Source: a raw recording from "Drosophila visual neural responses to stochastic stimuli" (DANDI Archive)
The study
The authors image neurons of the motion-detection circuit in the optic lobe of living fruit flies during visual stimulation. They alter ion channel expression in single cell types to ask how the timing of excitatory and inhibitory inputs to the direction-selective T4 and T5 cells sets the speed tuning of motion detection.

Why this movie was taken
It is one recording of many, from a control female with no manipulation listed (Mi1_ArcLD); other flies in the set express the sodium channel NaChBac in Mi1. Mi1 neurons, excitatory inputs to T4, carry the voltage indicator ArcLight, which dims slightly on depolarisation. Single grey panel: two-photon fluorescence, 930 nm excitation. 195 frames cover 0 to 59.69 s, about 0.31 s apart, each averaging 4 raw frames (5587-6366 of 8497). Times assume 13 Hz; a series header says 3 Hz, taken to be an error. The stimulus shown during the clip is not stored. Frames appear already motion-corrected, so margins or jumps may occur; 1 px smoothing, fixed contrast, gamma 0.8, no bleaching correction by us. Scale not recorded; orientation may be rotated or mirrored. Voltage signals may be too small to see; horizontal stripes or uniform flicker are probably stray stimulus light. The clip was not chosen for its content and may be uneventful.

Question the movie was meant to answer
Does ArcLight fluorescence in control Mi1 neurons change over time during the visual stimulus session, and if so, where and how?

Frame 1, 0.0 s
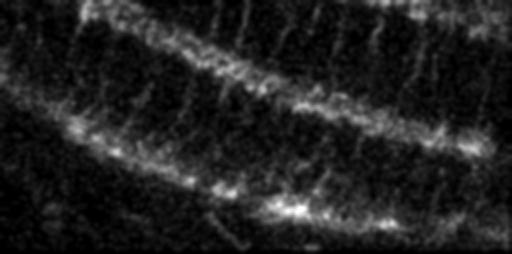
Mi1 neurons repeat once per column across the fly's medulla, and here many of them carry ArcLight on their membranes. Each sends a thin neurite through the layers and branches at set depths. From known Mi1 anatomy, the complete middle band is probably layer M5, and the flanking bands are M1 and M9/10. The lower band bulges outward, and beyond it lie a few thin processes and a faint rounded patch that could be cell-body fibres and a cell body. I would therefore guess that it is M1 and the cut-off upper band M9/10, but this frame cannot settle it. The faint strands between bands are neurites crossing the layers.

In other work, the lamina cell L1 gives Mi1 glutamatergic input in M1 and M5 that rises at light OFF and falls at light ON, and the inhibitory chloride channel GluClα is needed for ON responses, with GABA receptors also contributing (PMC6845231). Light increments thus depolarise Mi1, whose cholinergic terminals in M9/10 excite T4, where this input's timing relative to inhibition helps set speed tuning. This control fly should show Mi1's normal voltage dynamics, without NaChBac.

The arbors look continuous and well labelled apart from gaps in M1. Their bright patches mostly reflect dense membrane or strong expression, since ArcLight also glows at rest. One frame is only a baseline: depolarisation would have to appear as later, slight dimming within the bands.

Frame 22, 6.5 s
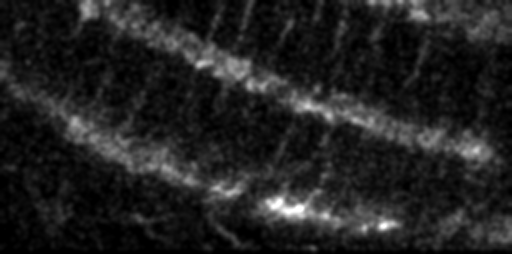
The Mi1 array shows no voltage response I can separate from noise over these 6.5 s. The presumed M1 and M5 bands each vary by about 2.5% from frame to frame with no lasting step. Two excursions stand out but last one frame each: the brightest M1 cluster is about 13% dimmer at 0.9 s, and both bands are 5 to 7% brighter at 4.3 s. A prolonged depolarisation shared by many columns would instead hold both layers down.

This does not mean the cells are silent. Mi1 signals mainly with graded potentials, and in other work its light responses peak within roughly a tenth of a second and change ArcLight by only a few percent. Averaging over 0.3 s would blunt such transients, and columns seeing different contrasts could respond out of step.

Between M1 and M5, single neurites fade and return, but averaged over the whole interval they are continuous. Their few membrane molecules yield few photons, so photon noise probably explains the flicker. The average also shows an upright neurite rising from the brightest cluster, and an oblique strand meeting its line just below M5. Outside the presumed M1 it reveals a small membrane ring with fibres, probably a cell body. Mi1 cell bodies lie outside M1, so this strengthens the layer order.

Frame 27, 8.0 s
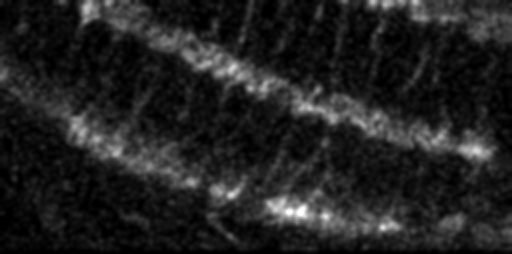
The Mi1 array still shows no voltage response I can separate from noise. The presumed M5 and M1 arbors stay within about 1% of their earlier average, with only frame-to-frame flicker, so nothing points to a depolarisation shared across columns and lasting most of this 1.5 s.

Above the bright M1 cluster, the upright neurite traceable at 6.5 s becomes broken, and by 7.4 to 8.0 s the oblique strand shows beside it, both seeming to meet just below M5. The strand is not new, since it was already present in the average of the first seconds. Voltage is a poor explanation: ArcLight changes by only a few percent, and a small, probably electrically compact cell should dim in its arbors too, which stay bright. So few photons come from these thin processes in each frame that chance alone can hide or reveal them, and no movement is required. Whether the two strands belong to one Mi1 or two cannot be settled here.

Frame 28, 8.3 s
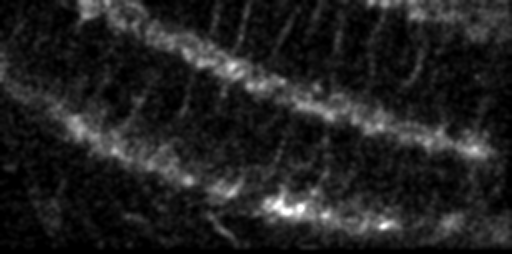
Mi1 again shows no voltage response I can separate from noise in this single 0.3 s step. The presumed M5 and M1 bands are within about 1% of their earlier averages, with no shared dimming that would suggest many columns depolarising together. One frame could, however, hide even a 5% change, because ordinary flicker is nearly that large.

The oblique strand above the brightest M1 cluster has faded, while the more upright, beaded neurite beside it can still be followed in pieces from M5 toward M1. Several neurites between M5 and the presumed M9/10 are also clearer. Such independent changes in fine processes, beside steady arbors, are what photon noise predicts, and they need neither voltage nor movement. For the same reason, the strand's absence from one frame says little about whether it joins the upright neurite.

The M1 cluster's bright spots rearrange. Hyperpolarisation would brighten ArcLight slightly but would not reshape the pattern, so this too is probably noise.

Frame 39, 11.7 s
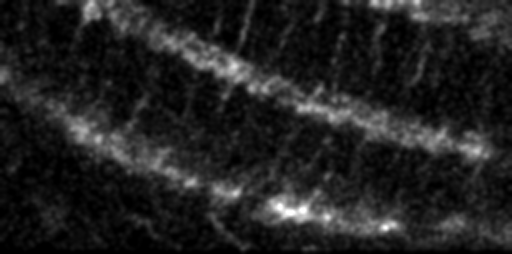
The Mi1 array again shows no voltage response I can separate from noise, now over 3.4 s. The presumed M5 and M1 arbors average within about 1 to 2% of their earlier levels. The brightest M1 cluster is about 2% below its mean around 10.5 s and about 9% above it at 11.4 s. This swing is brief and local, M5 does not show it for long, and it is no larger than the cluster's other single-frame excursions, so I cannot read it as hyperpolarisation. Responses that are brief or out of step between columns could still be hidden.

The neurites add anatomical evidence. The oblique strand comes back in the same place around 9.5 to 9.8 s and is still faintly there at 11.7 s, while a short process rising from the cluster's edge recurs throughout. Averaged over the interval, the strand is continuous, so it is a stable neurite whose visibility in single frames is limited by photon noise. Its upper end again lies near the bead below M5, but whether it joins the upright neurite or only passes close to it remains open.

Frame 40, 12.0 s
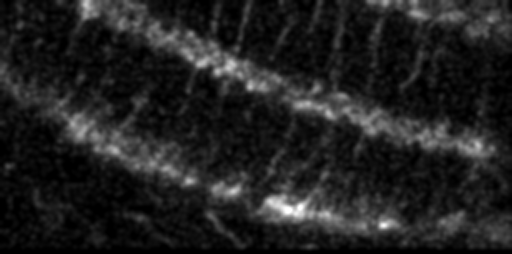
The Mi1 array shows no voltage response I can separate from noise in this 0.3 s step. The presumed M5 and M1 arbors are within about 1% of their averages over the movie so far. The neighbouring neurite left of the brightest cluster's own upright one is unusually clear, and some neurites between M5 and the presumed M9/10 are easy to follow. Taken as a group, however, the M5–M9/10 neurites are no brighter than in many other frames, so there is no joint event to explain. Shared hyperpolarisation would brighten ArcLight by a few percent in the arbors too, and they do not brighten. Photon noise in thin processes is enough.

The clearer view adds some wiring. The short process at the edge of the brightest M1 cluster now runs almost unbroken into the bead above it, so it is probably the lower end of the upright neurite, where a Mi1 cell links its M1 arbor toward M5. The oblique strand is still faintly present, but whether it joins that neurite remains open.

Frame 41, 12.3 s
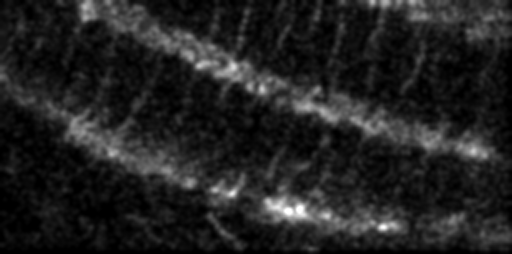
Mi1 shows no voltage response I can separate from noise in this 0.3 s step. The presumed M5 and M1 arbors change by about 1% or less, with only their fine bright spots rearranging.

The neurites change in different directions from column to column. Above the brightest M1 cluster, the process that ran into the bead at 12.0 s breaks into faint pieces, and a short neurite hanging below M5 nearby disappears. Several columns away, another Mi1 neurite becomes traceable from M1 most of the way to M5, and a short process appears at the smaller M1 cluster. Columns could respond differently, but a few percent change in ArcLight would not erase or reveal whole neurites beside steady arbors. Photon noise predicts just such independent changes.

The faint pieces still line up between the cluster's edge and a bead just below M5, which fits a single upright neurite. Only the lower, sideways piece of the oblique strand is clear, so its junction is still unresolved.

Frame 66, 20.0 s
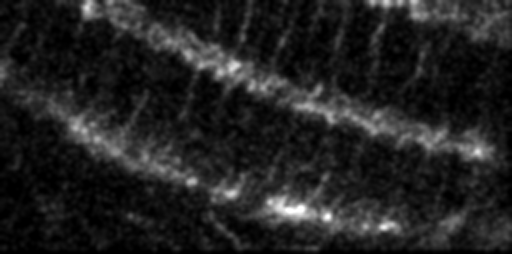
The Mi1 array shows no voltage response I can separate from noise over these 7.7 s. The presumed M5 and M1 arbors average the same, within about 1%, as before, so neither lasting depolarisation nor strong bleaching, which would mimic it, is apparent. At 15.7 s presumed M1 and its brightest cluster are about 7% dimmer for one frame and have recovered by the next. Without stimulus times, one such frame cannot be told from the ordinary flicker. Brief or column-specific responses could still be averaged away.

The wiring becomes clearer. At 16.0 s the upright neurite can be followed with small gaps from the bead below M5, along a curved middle stretch, to the edge of the brightest M1 cluster; at 20.0 s only its lower part is distinct. This strengthens the single-neurite reading. The oblique strand returns at 13.5 s, its upper end near the same bead, so a branch or a close crossing both remain possible.

A neighbouring neurite spans most of the M5–M1 gap at 18.8 s, then fades. Another, hanging below M5 several columns away, is clear at 14.8 and 20.0 s, but it was already visible in the first seconds and its average brightness has not changed. It has therefore been there throughout, seen when enough photons arrive.

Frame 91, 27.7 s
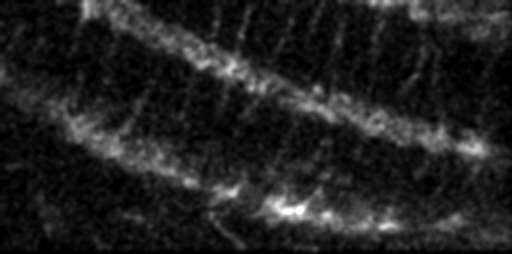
The Mi1 array shows no voltage response I can separate from noise over these 7.7 s. The presumed M5 and M1 bands average within 1% of the previous interval and neither dim steadily nor step. The brightest M1 cluster is 8 to 10% above its mean at 25.8 to 26.2 s, but M5 is about 5% below its mean at 25.8 s, and a compact Mi1 should not change in opposite directions in two layers. A lasting depolarisation or strong bleaching is therefore still unsupported, while brief or out-of-step responses could be averaged away.

The oblique strand shows more of its shape. At 21.2 s it descends from just below M5, then curves sideways toward the neighbouring column, and a similar bend recurs around 25.2 to 26.5 s. Averaged over the interval, the sideways stretch turns down again and meets the short process on the far edge of the brightest M1 cluster. The strand is therefore a real process that probably reaches M1, perhaps as a side branch of this Mi1 or as a neurite from another labelled cell. The upright neurite rises separately from the cluster's other edge through its bead, and its faint upper part converges with the strand below M5, so a junction or close crossing remains possible. By 27.7 s both are broken above the bead while the arbors stay bright, as photon noise would produce.

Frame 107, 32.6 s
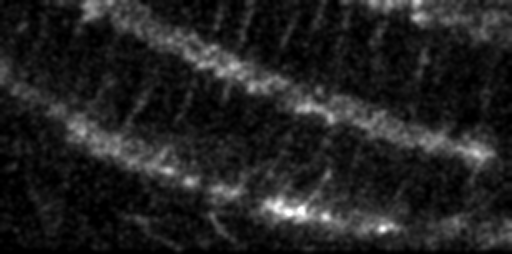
The Mi1 array shows no voltage response I can separate from noise over these 4.9 s. The presumed M5 and M1 bands keep their average level. The brightest M1 cluster is about 10% dimmer at 29.2 s and presumed M1 about 7% dimmer at 32.0 s, each briefly and without a matching drop in M5. A prolonged depolarisation shared across columns remains unsupported, while brief or out-of-step responses could be averaged away.

The upright neurite's lower part, blurred at 28.6 s, is linked to its bead again by 29.2 s and runs almost unbroken from the brightest M1 cluster by 31.7 to 32.6 s. A faint upper piece lines up toward M5, again fitting one Mi1 neurite. The oblique strand is seen only in pieces in single frames but is complete in the interval's average, so its flicker is photon noise.

Beyond M1, a second thin process is traceable at 32.6 s, beside the one seen throughout. It too has been there since the first seconds, as have several fainter fibres and the small membrane ring among them. Mi1 cell bodies are known to lie outside M1, so this ring and its fibres support the reading of this band as M1.

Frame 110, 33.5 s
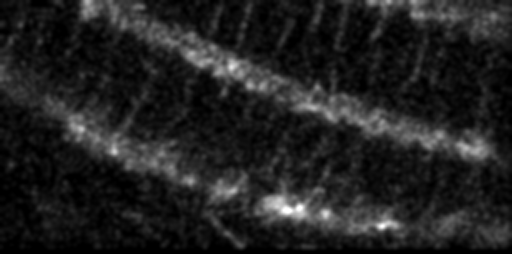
The Mi1 array shows no voltage response I can separate from noise over this 0.9 s. Presumed M1 averages about 3% below its mean, reaching 6 to 7% at 33.2 s, while M5 does not change and the brightest M1 cluster falls by only about 1%. Depolarisation should spread through a small cell and dim M5 as well, and three frames of ordinary flicker can give a dip of this size, so I would not read it as voltage.

Neurites between M5 and the presumed M9/10 are jointly fainter at 32.9 s and back to usual by 33.5 s, as the whole tissue is slightly displaced, so a small brain movement probably contributes here. The other changes look independent: the upright neurite's bead weakens after 32.6 s though its lower part still leaves the M1 cluster, and a neighbouring column's neurite spans much of the M5–M1 gap at 32.9 s, then fades. Photon noise is enough for these.

The oblique strand returns at 32.9 to 33.2 s, descending from just below M5 and bending sideways, which supports a real process but not a definite junction. Beyond M1, only a fragment of the second fibre is visible by 33.5 s while the first persists. For so dim a process this is expected, and it does not weaken the layer assignment.

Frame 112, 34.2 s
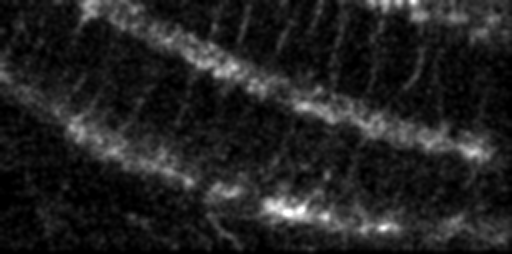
The Mi1 array shows no voltage response I can separate from noise over this 0.7 s. M5 stays at its mean, presumed M1 returns from about 3% to near its mean, and the brightest M1 cluster is about 3% above its mean while the smaller one beside it is about 6% below. Shared depolarisation would not move neighbouring columns in opposite directions, and these changes are within the ordinary flicker.

At 34.2 s the neurites between M5 and the presumed M9/10 are easy to trace in several neighbouring columns, and one shows a distinct bend. This neurite had the same bend in the first frame, so it is the cell's own shape. As a group these neurites are only modestly brighter than average, within what photon noise gives. Toward the far end of the M5–M1 gap, several faint parallel neurites also appear, in keeping with Mi1's repeating columnar layout. Meanwhile a short process below M5 shows at 33.8 s and is lost by 34.2 s.

The upright neurite still leaves the M1 cluster toward its bead, but its upper part is not traceable, so its relation to the oblique strand stays unresolved.

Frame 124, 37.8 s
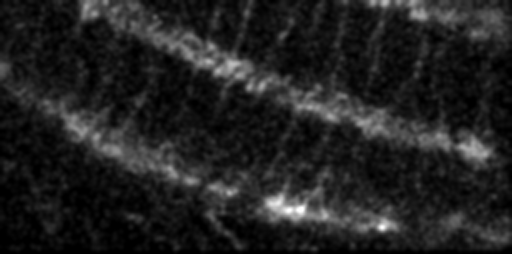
The Mi1 array shows no voltage response I can separate from noise over these 3.6 s. The presumed M5 and M1 bands flicker around levels within about 1% of their means, and the brightest M1 cluster stays strong, so a prolonged depolarisation shared across columns is still unsupported. One local change is larger: the smaller M1 cluster drops about 19% below its mean in the frame at 37.8 s, while the brightest cluster does not drop nearly as far. Depolarisation has the right sign, but the drop greatly exceeds the few percent expected from ArcLight, so noise or a slight local movement is likelier.

The upright neurite keeps its base on the M1 cluster, and at 34.8 and 37.8 s this base looks forked, with one leg reaching the cluster and the other the bright spot beside it. The cell probably begins to branch into its M1 arbor here. The oblique strand shows its sideways bend again at 36.6 s, clear of that base, which supports a separate process or side branch. The neighbouring neurite leaves M5 at 34.8 and 37.8 s but is broken in between. A short process on the cluster lies near its lower end, yet the two do not clearly connect.

Beyond M1, the second fibre runs beside the first again at 34.8 s, then fades, as expected of a dim but permanent process.

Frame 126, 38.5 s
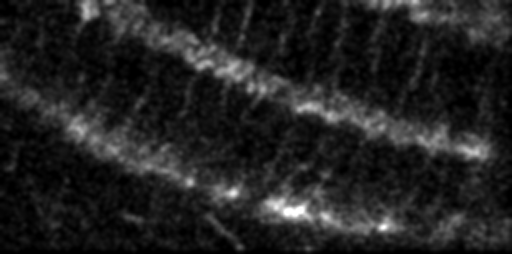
The Mi1 array shows no voltage response I can separate from noise over this 0.7 s. The presumed M5 and M1 bands stay within their ordinary flicker. The smaller M1 cluster, about 19% below its mean at 37.8 s, is still about 10% low at 38.2 s and about 5% above it at 38.5 s. Its bright spot at 38.5 s is therefore mainly the end of a brief local dip, not a hyperpolarisation. A few tenths of a second would suit a Mi1 response, but the size and confinement to one patch make noise or slight movement likelier.

The wiring near the brightest cluster is more informative. At 38.5 s a short process leaves the cluster obliquely and reaches a small bead that was already faintly there at 37.8 and 38.2 s, so the bead is probably real membrane. This path leans away from the neighbouring neurite, making it less likely that the short process is that neurite's lower end. The bead lies where the oblique strand has its sideways stretch, so the short process is probably that strand's own way down into M1. The forked base of the upright neurite is still visible at 38.2 s but not clearly at 38.5 s, so it has lasted at least two frames.

Meanwhile the neighbouring neurite fragments and another short process appears below M5, as photon noise would produce.

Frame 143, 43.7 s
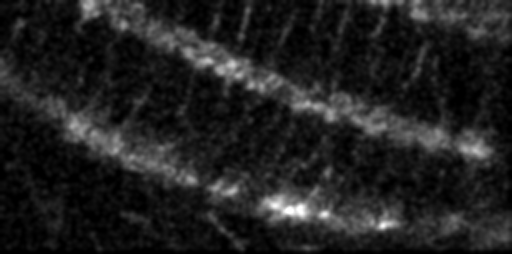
The Mi1 array shows no voltage response I can separate from noise over these 5.2 s. The presumed M5 and M1 arbors flicker without a lasting drop and average within 1% of their means, and the brightest M1 cluster stays strong. Prolonged depolarisation across columns remains unsupported; brief or out-of-step responses could still be averaged away.

The upright neurite is well supported: it links the cluster to its bead almost unbroken at 41.2 and 42.8 s, and in pieces otherwise. The oblique strand curves sideways from below M5 at 39.4 s, and its bend passes where the small bead lay at 38.5 s, so that bead probably belongs to this strand. At 41.2 s the strand's lower part runs beside the upright neurite's bead rather than into it. Averaged over the interval, faint membrane continues upward from that bead and meets the strand just below M5. Any junction would therefore lie there. A fork or a close crossing both remain possible.

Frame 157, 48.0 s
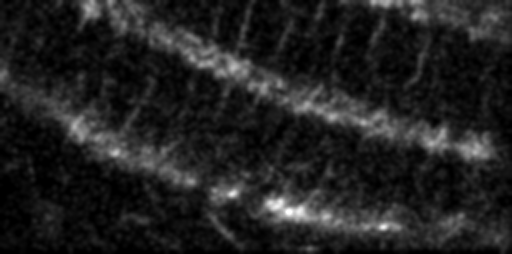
The Mi1 array shows no voltage response I can separate from noise over these 4.3 s. The presumed M5 and M1 arbors flicker without a clear step, averaging about 1% or less below their means, and the brightest M1 cluster keeps its strength. A prolonged depolarisation shared across columns remains unsupported. Brief or out-of-step responses could still be averaged away.

The neurites above that cluster separate best at 45.8 s. The oblique strand descends from just below M5 to its sideways bend, while the upright neurite rises beside it from M1, with a gap between them. At 46.5 s the upright neurite runs unbroken to its bead, and faint pieces above line up toward M5, where it converges with the strand, so a fork or close crossing remains possible. Its base again looks forked at 46.5 s, in the same place as at 37.8 s, which makes branching into M1 likely.

Between M5 and the presumed M9/10, the bent neurite keeps its bend from 45.2 to 48.0 s, again as the cell's stable shape rather than motion.

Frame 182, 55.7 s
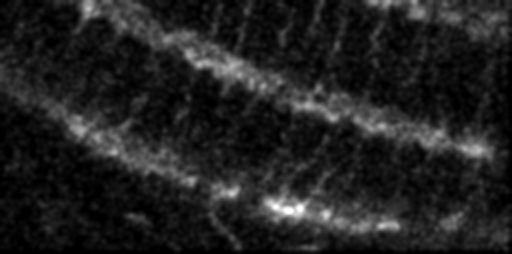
The Mi1 array gives its largest shared dimming at 49.8 s: for one frame M5 is about 8% below its mean, presumed M1 about 5% and the brightest M1 cluster about 11%. The next frame is normal again, and several weaker low frames follow up to 52.6 s. Depolarisation shared by many columns would have this sign, but an unresponsive cause such as a brief dip in excitation or a movement of the brain would look the same, and the stimulus is unknown. Over the whole interval M5 averages about 2% and M1 about 1% below their means, too little and too gradual to assign to voltage.

At 49.2 s the upright neurite rises from the cluster through its bead, and faint membrane above it converges with the oblique strand at a spot just below M5. After its bend, the strand turns down toward the cluster's other edge, through the short process there, and a fainter version of this path returns at 55.7 s. Strand and upright neurite thus reach opposite edges of one M1 cluster from a common point below M5. One Mi1 forking there or two cells crossing would both fit.

Beyond M1, the persistent fibre reaches close to the smaller M1 cluster at 55.7 s, as a cell-body fibre would, though its far end is out of view.

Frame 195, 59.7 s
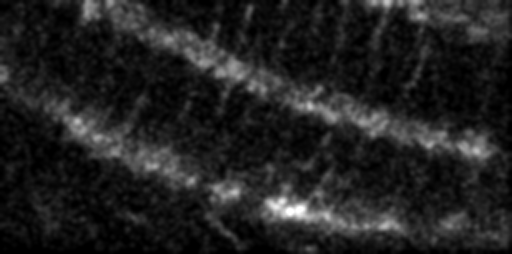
The Mi1 array ends the clip without a voltage response I can separate from noise. Over these 4.0 s the presumed M5 and M1 arbors flicker about 1% below their means for the minute, and the brightest M1 cluster stays strong. Across the whole minute there is a small slow decline: in the second half M5 averages about 1.6% and M1 about 1.2% lower than in the first. The fall is uneven, from about 4% per minute in some columns to none in others, so bleaching or slow focus drift is likelier than a shared depolarisation, though ArcLight alone cannot tell them apart. Control Mi1 cells may still have responded briefly or out of step, which only stimulus-aligned averaging by column could test.

The neighbouring neurite crosses most of the M5–M1 gap at 56.3 s and points toward one edge of the brightest cluster, but fades before reaching it, while the upright neurite leaves the other edge. The oblique strand returns at 57.8 and 59.7 s with its sideways bend. In the interval's average it again turns down into the cluster, and only its junction near M5 remains unresolved.

Between M5 and the presumed M9/10, the bent neurite is clear at 56.3 s. It is no brighter than its average over the minute, so it has not moved into view.

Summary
Mi1 neurons repeat in each column of the fly's medulla, joining layered arbors by thin neurites. In other work, L1 gives them glutamatergic input in M1 and M5; light increments relieve inhibition, partly through GluClα and partly through GABA receptors, and Mi1 depolarises (PMC6845231) and excites T4 from M9/10. Here the complete middle band is probably M5, the clustered band M1 and the cut-off band M9/10. A small membrane ring, probably a cell body, and several fibres lie outside the clustered band in every part of the movie, which makes this order likely, since Mi1 cell bodies lie outside M1.

From 0 to 59.7 s, the ArcLight-labelled arbors flickered by about 2.5% per frame. Their largest shared dimming lasted one frame (49.8 s, about 8% in M5 and 5% in M1), and M5 and M1 were 1.6% and 1.2% lower in the second half than in the first. Single neurites seemed to come and go, but their brightness varied independently from frame to frame by about as much as photon noise predicts, and averages of every interval show the same continuous neurites. I saw no convincing growth, retraction or other remodelling.

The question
The movie answers only partly. The signal does change, but nothing can be assigned to voltage. Flicker is shared by M1 and M5 stretches recorded at the same moment of the scan (correlation up to about 0.5), not by M1 and M5 over the same columns (about −0.1). It therefore looks like a common optical cause, stray light or brief motion rather than each column's voltage. The slow decline is uneven, from none to about 4% per minute, and fits bleaching or focus drift as well as a slow depolarisation. A dimming of 3% or more shared by the columns of either band for 5 s would have stood out, and one of 2% usually would; a single-frame change of 5% usually would not. The presumed M9/10 band, where Mi1 contacts T4, is too cut off to judge well. In another control fly of the set, the arbors swing together by about 5 to 8% over seconds, apparently unrelated to sideways shifts, so coherent signals can be detected in such recordings, though their cause was not established. Without stimulus times, this does not show that Mi1 was silent.

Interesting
1. Two processes reach opposite edges of the brightest M1 cluster from about the same spot just below M5: an upright, beaded neurite with a forked base, and an oblique strand that bends sideways and then turns down (21.2, 45.8, 49.2 s and all averages). I am confident both are real and stable. They could be one Mi1 that forks, or two cells that cross; single-cell labelling, compared with connectome reconstructions, could decide.

2. The brightest M1 cluster may hold arbors of more than one Mi1 cell, because a neighbouring neurite also points toward its edge (56.3 s) but fades before reaching it. Stronger expression or denser membrane could also explain its brightness. Confidence is low; a z-stack with sparse multicolour labelling would test it.

3. Presumed M1 has a gap between its brightest and smaller clusters throughout, where it is about a third as bright as the smaller cluster, while M5 looks continuous over it. A column could lack label, M1 arbors could be more compact, or the section could tilt. The gap is clear, its cause uncertain; a z-stack with a column marker and a second Mi1 driver would test it.

